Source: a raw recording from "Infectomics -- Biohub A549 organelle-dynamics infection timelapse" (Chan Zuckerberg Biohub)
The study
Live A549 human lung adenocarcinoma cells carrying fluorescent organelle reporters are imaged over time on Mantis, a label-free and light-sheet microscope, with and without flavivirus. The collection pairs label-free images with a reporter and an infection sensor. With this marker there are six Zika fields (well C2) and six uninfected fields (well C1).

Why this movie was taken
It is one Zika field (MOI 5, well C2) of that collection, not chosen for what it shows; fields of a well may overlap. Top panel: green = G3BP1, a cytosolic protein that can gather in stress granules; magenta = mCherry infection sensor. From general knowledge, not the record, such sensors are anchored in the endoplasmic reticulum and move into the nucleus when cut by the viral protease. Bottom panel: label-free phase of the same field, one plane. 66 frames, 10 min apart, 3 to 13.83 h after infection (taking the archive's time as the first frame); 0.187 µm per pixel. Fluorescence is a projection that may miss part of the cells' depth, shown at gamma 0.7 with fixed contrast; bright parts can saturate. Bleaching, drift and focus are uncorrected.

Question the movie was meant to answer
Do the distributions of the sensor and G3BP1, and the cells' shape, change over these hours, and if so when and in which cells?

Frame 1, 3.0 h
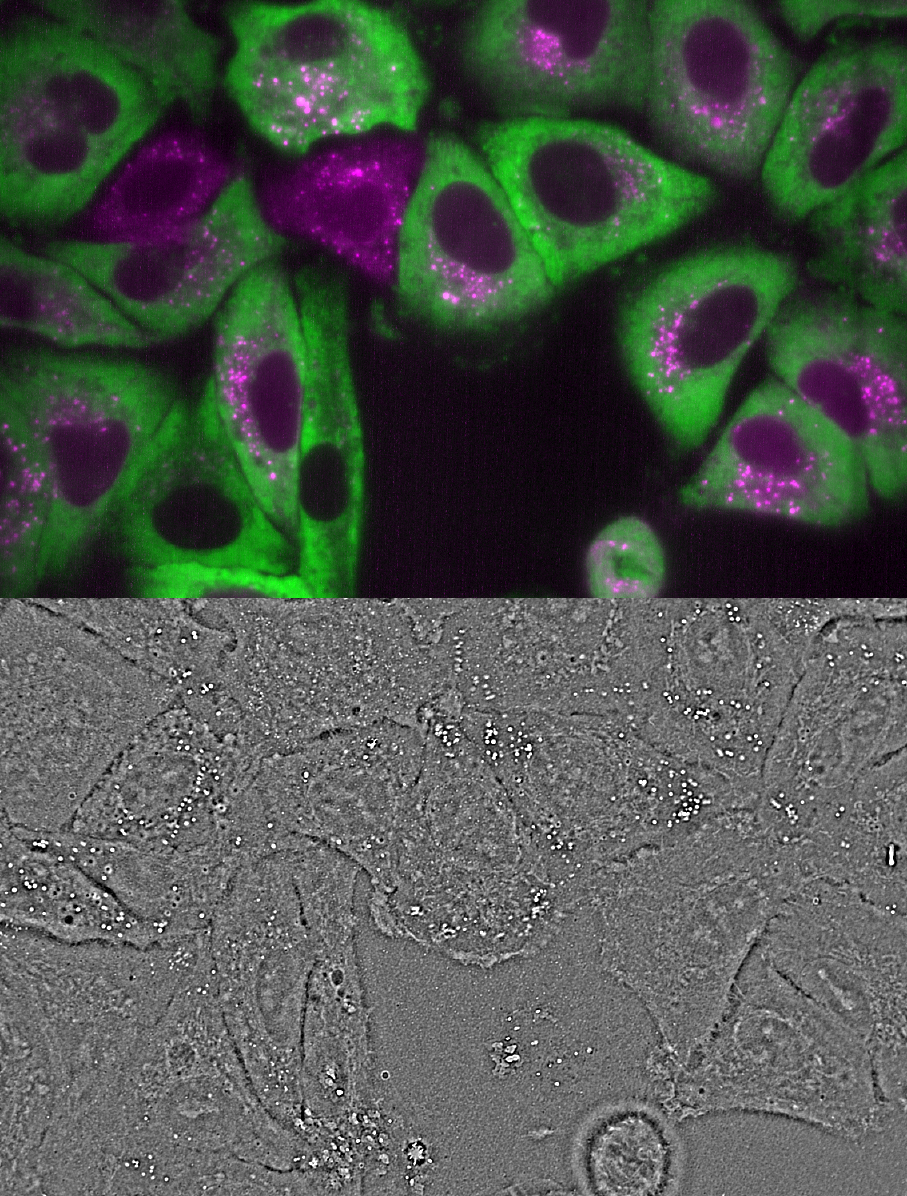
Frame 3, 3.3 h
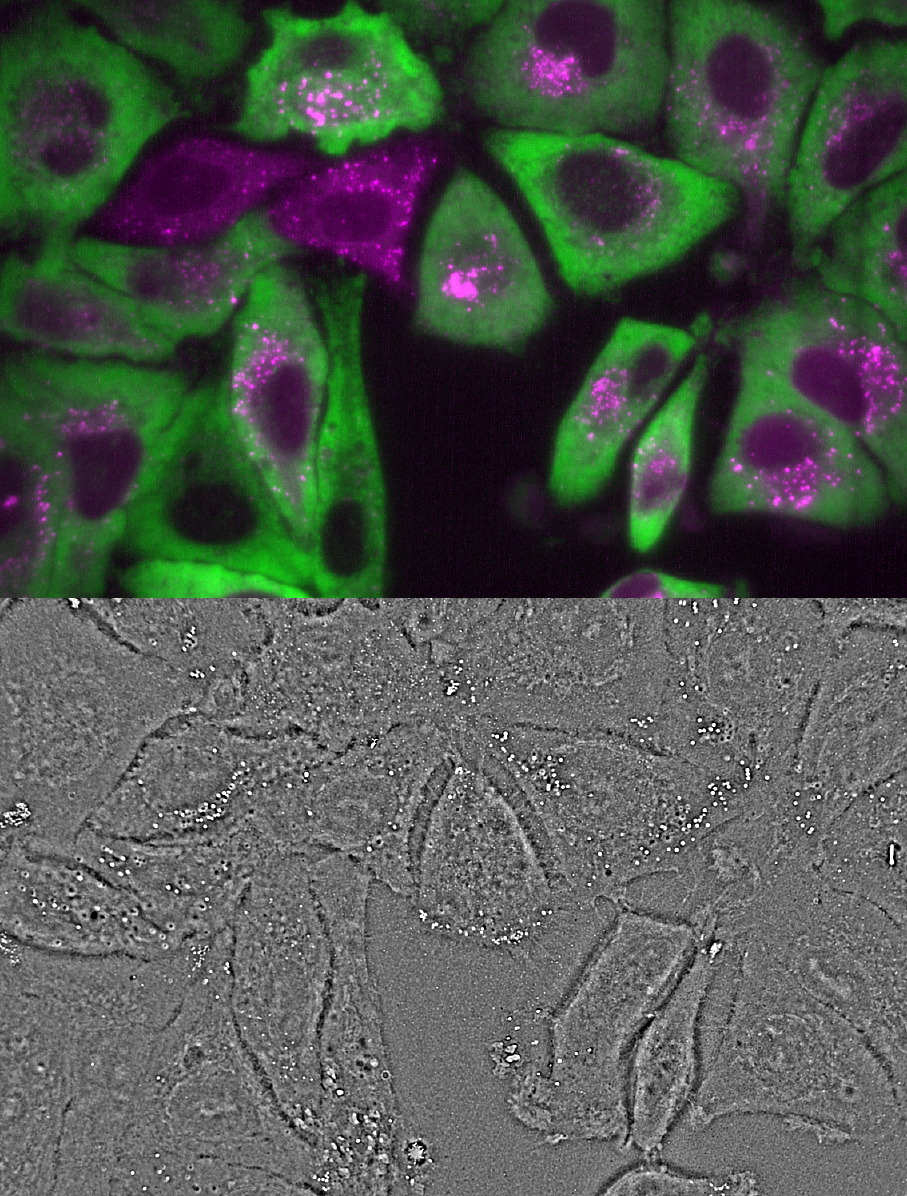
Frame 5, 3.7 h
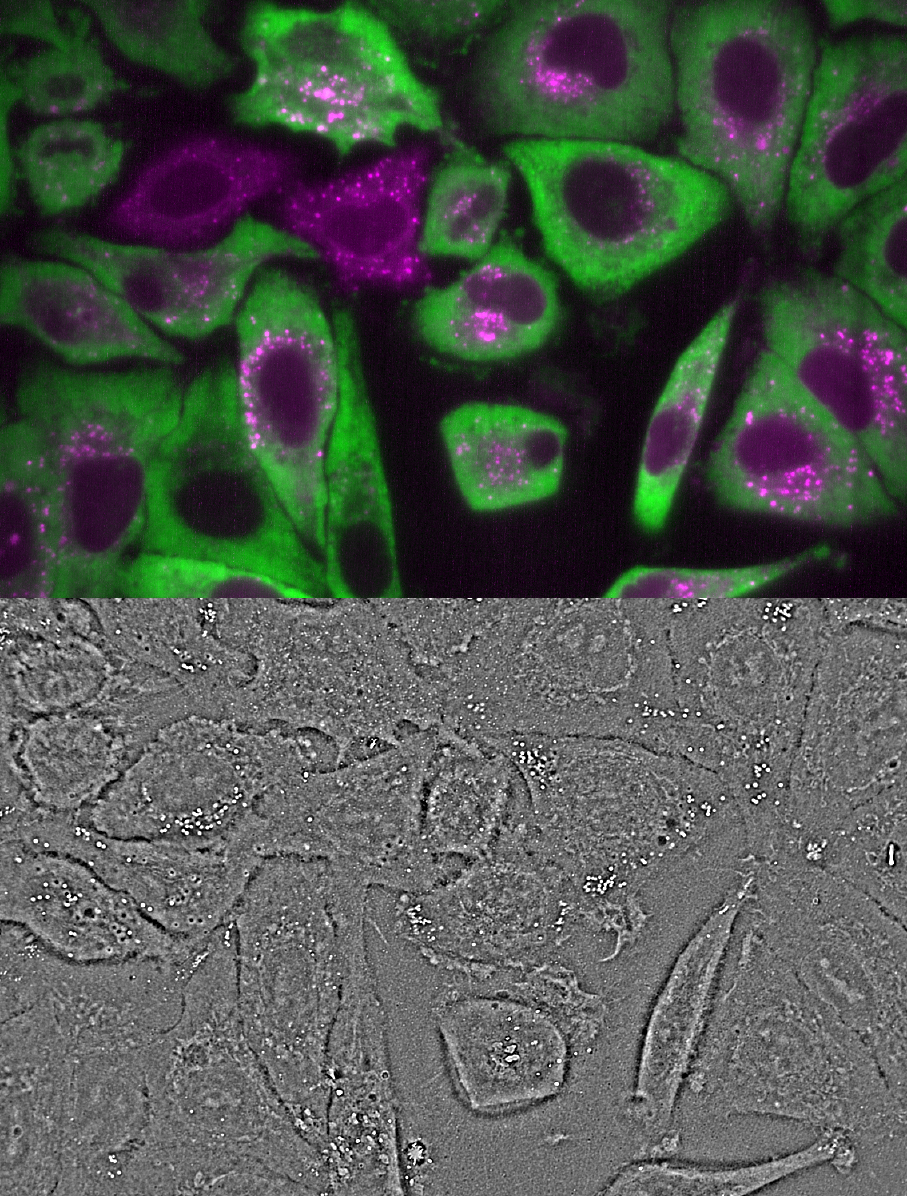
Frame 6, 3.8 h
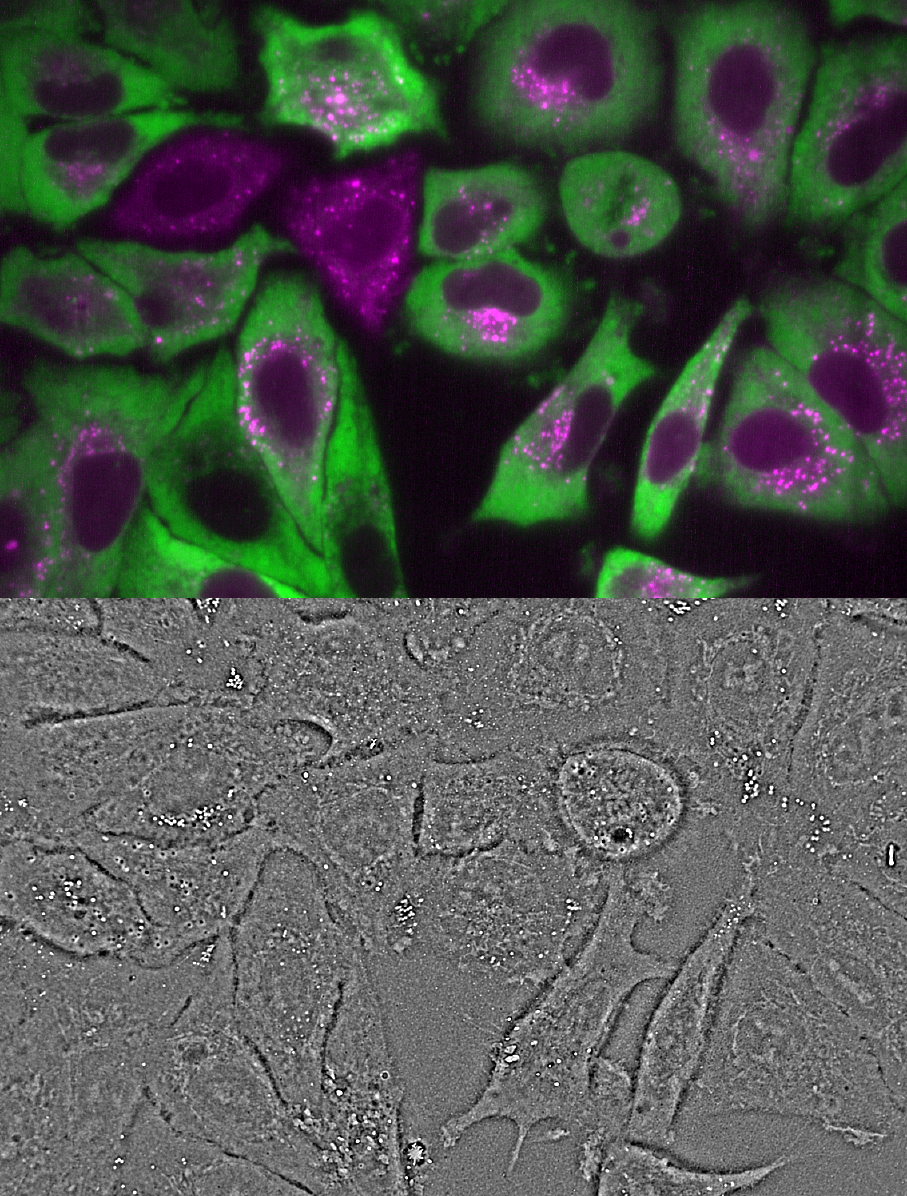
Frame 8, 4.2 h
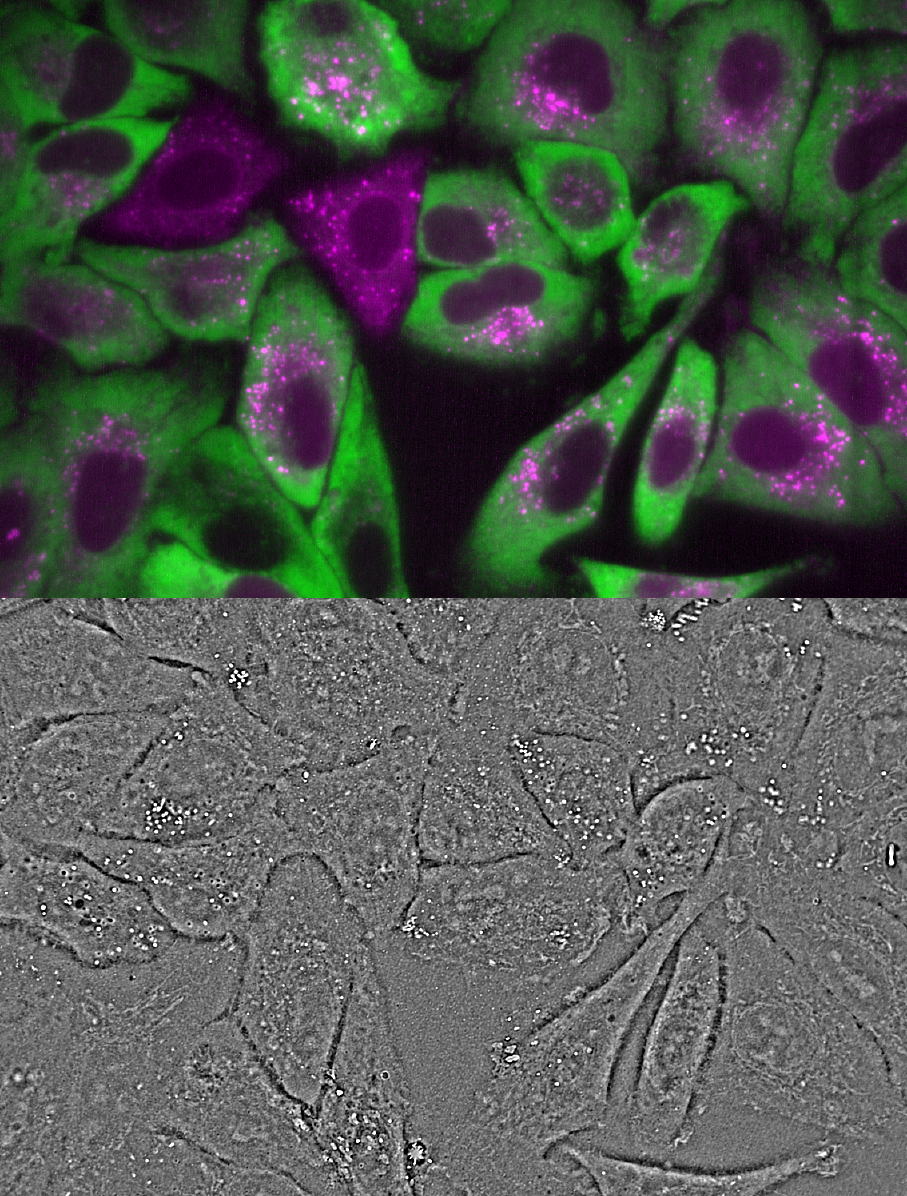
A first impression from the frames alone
The cells' own clocks disagree with the stated 10 min interval. Frames: one dim-nucleus cell completes birth-to-mitosis in about 56 intervals, 9.3 h as stated. Several cells go from an intact nucleus through a rounded stage to two daughters with nuclei in only two or three intervals, and many cells in one field divide. Knowledge: A549 doubles in roughly a day (about 27 h in work cited earlier), and mitosis with re-spreading usually takes most of an hour or more. Inference: an interval near 30 min would make this cycle about 28 h and put sensor loading and death at later, more usual Zika times. Every rate and onset time in this record would then change, but not the order of events.

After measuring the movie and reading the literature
Dividing cells suggest frames exceed 10 minutes apart
In all 54 scored divisions, infected or not, cells lacked a normal nucleus for only one or two frames, and three tracked cells finished a whole cycle in 56-59 frames, so the stated 10-minute spacing is probably two to three times too short, although no raw timestamp was available to prove it.

The decisive test, raw hardware timestamps, could not be run: the record only repeats 10 min. What follows is biological evidence against that figure.

The first reader's key cell is real. In the Zika field it is in cytokinesis at frame 4 and, followed through every frame, rounds at frame 60 and is two cells at frame 61. At 10 min that is a 9.3-9.5 h cycle. In uninfected field C1_000001 a mother divides at frames 5-6 and both daughters, also followed through every frame, divide at frames 63-65, or 58-59 intervals. These are three cells in two wells, two of them sisters. Other early-born cells in the main movie did not finish a cycle, so the completed ones are a fast, selected group.

Mitosis is the stronger clock because it is not censored in this way. In 54 of 54 divisions across five fields, 34 of them uninfected, cells lacked a normal nucleus for one or two frames and never three (one observer, by eye). The mean is about 1.3-1.5, with one control field nearer two. An automated measure of the dark nucleus fully brackets nuclear loss within two intervals in 9 of 14 divisions; the rest failed mainly in segmentation. Single-plane phase shows the same sequence in seven divisions, so the fluorescence projection is unlikely to have produced it. Thinning of the raw series could have produced it and is one candidate cause.

Published A549 figures set the scale: 30 min on average from mitotic entry to anaphase (PMC3180452) and a 19 h doubling time (PMC6039982). At 10 min spacing, nuclear loss and return would take under 20 min. Allowing 30-40 min without a nucleus, my estimate, gives about 20-31 min per frame. The cycle gives about 19-30 min. The ratio of the two clocks is ordinary, so one scale error explains both.

I infer that the spacing is two to three times the stated value. Twenty and thirty minutes are not separated: the slower control field and the censoring favour twenty, the fastest mitoses allow thirty. Published endpoints also differ from mine. The cause is untested, and shared intensity steps at frames 14-15 and 32-33 hint at uneven acquisition.

If right, the film spans roughly 22-33 h instead of 10.8, so times quoted in hours need rescaling while the order of events stands. No paper for the data was found. The biology is ordinary; the use is a warning about these five movies' time axis.

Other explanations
(a) 10 min is right and these cells are truly fast. For: the record. Against: 54 of 54 divisions and 3 of 3 full cycles would be quicker than published A549 figures by a similar factor in both wells. About 0.05.
(b) Thinned archive (every second or third time point). Fits all data equally; not separable from wrong metadata without raw timestamps. A mechanism inside the best explanation, about 0.2.
(c) Occasional pauses only. For: level steps at f14-15 and f32-33. Against: 1-2 frame mitoses occur from f3 to f64. About 0.03.
(d) Mistracking. For: cells touch. Against: every frame viewed for the main cell and both uninfected sisters, no swap seen; it would not explain mitosis. About 0.03 for any one cell.
(e) Zika speeds division. Against: 34 of 34 uninfected divisions behave alike. Under 0.01.
(f) Projection hides nuclei. A projection could blur a small telophase nucleus, which would make mitosis look longer, not shorter; single-plane phase agrees in 7 divisions. About 0.01.

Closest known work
PMC3180452 (passages opened) is nearest: A549 H2B-GFP, 5 min imaging, mean mitotic duration 30 min. Same line; different endpoints, different reporter, no time-base question. It also shows sampling interval affects measured mitotic duration.
PMC6039982 (passages opened): A549 tracking, control doubling time 19 h from a short recording.
PMC7927118 (passages opened): division times 31 h (BT549) and 21.5 h (RPE); other lines.
PMC9640912 (passages opened): ER-anchored protease sensor, dengue, U2OS, nuclear signal from about 8 h, half-maximal about 14 h; other virus and cells, weak support only.
What is left as new: only that this dataset's stated interval conflicts with its cells; no new biology.

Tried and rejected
Frame correlation and registration for duplicates or a splice: none; stage jitter is largely shared between fields and does not date frames. Brightness and phase blanks as an acquisition log: shared steps but no interval. Mitotic index cannot reveal the interval; population growth is confounded by migration into the gap. Automated nucleus segmentation was incomplete (9 of 14 bracketed) and only supports the visual scoring. Sensor onset judged too variable as a clock. The first reader's 27 h doubling time was not traced; 19 h was found. Visual scoring was by one observer, not blind.

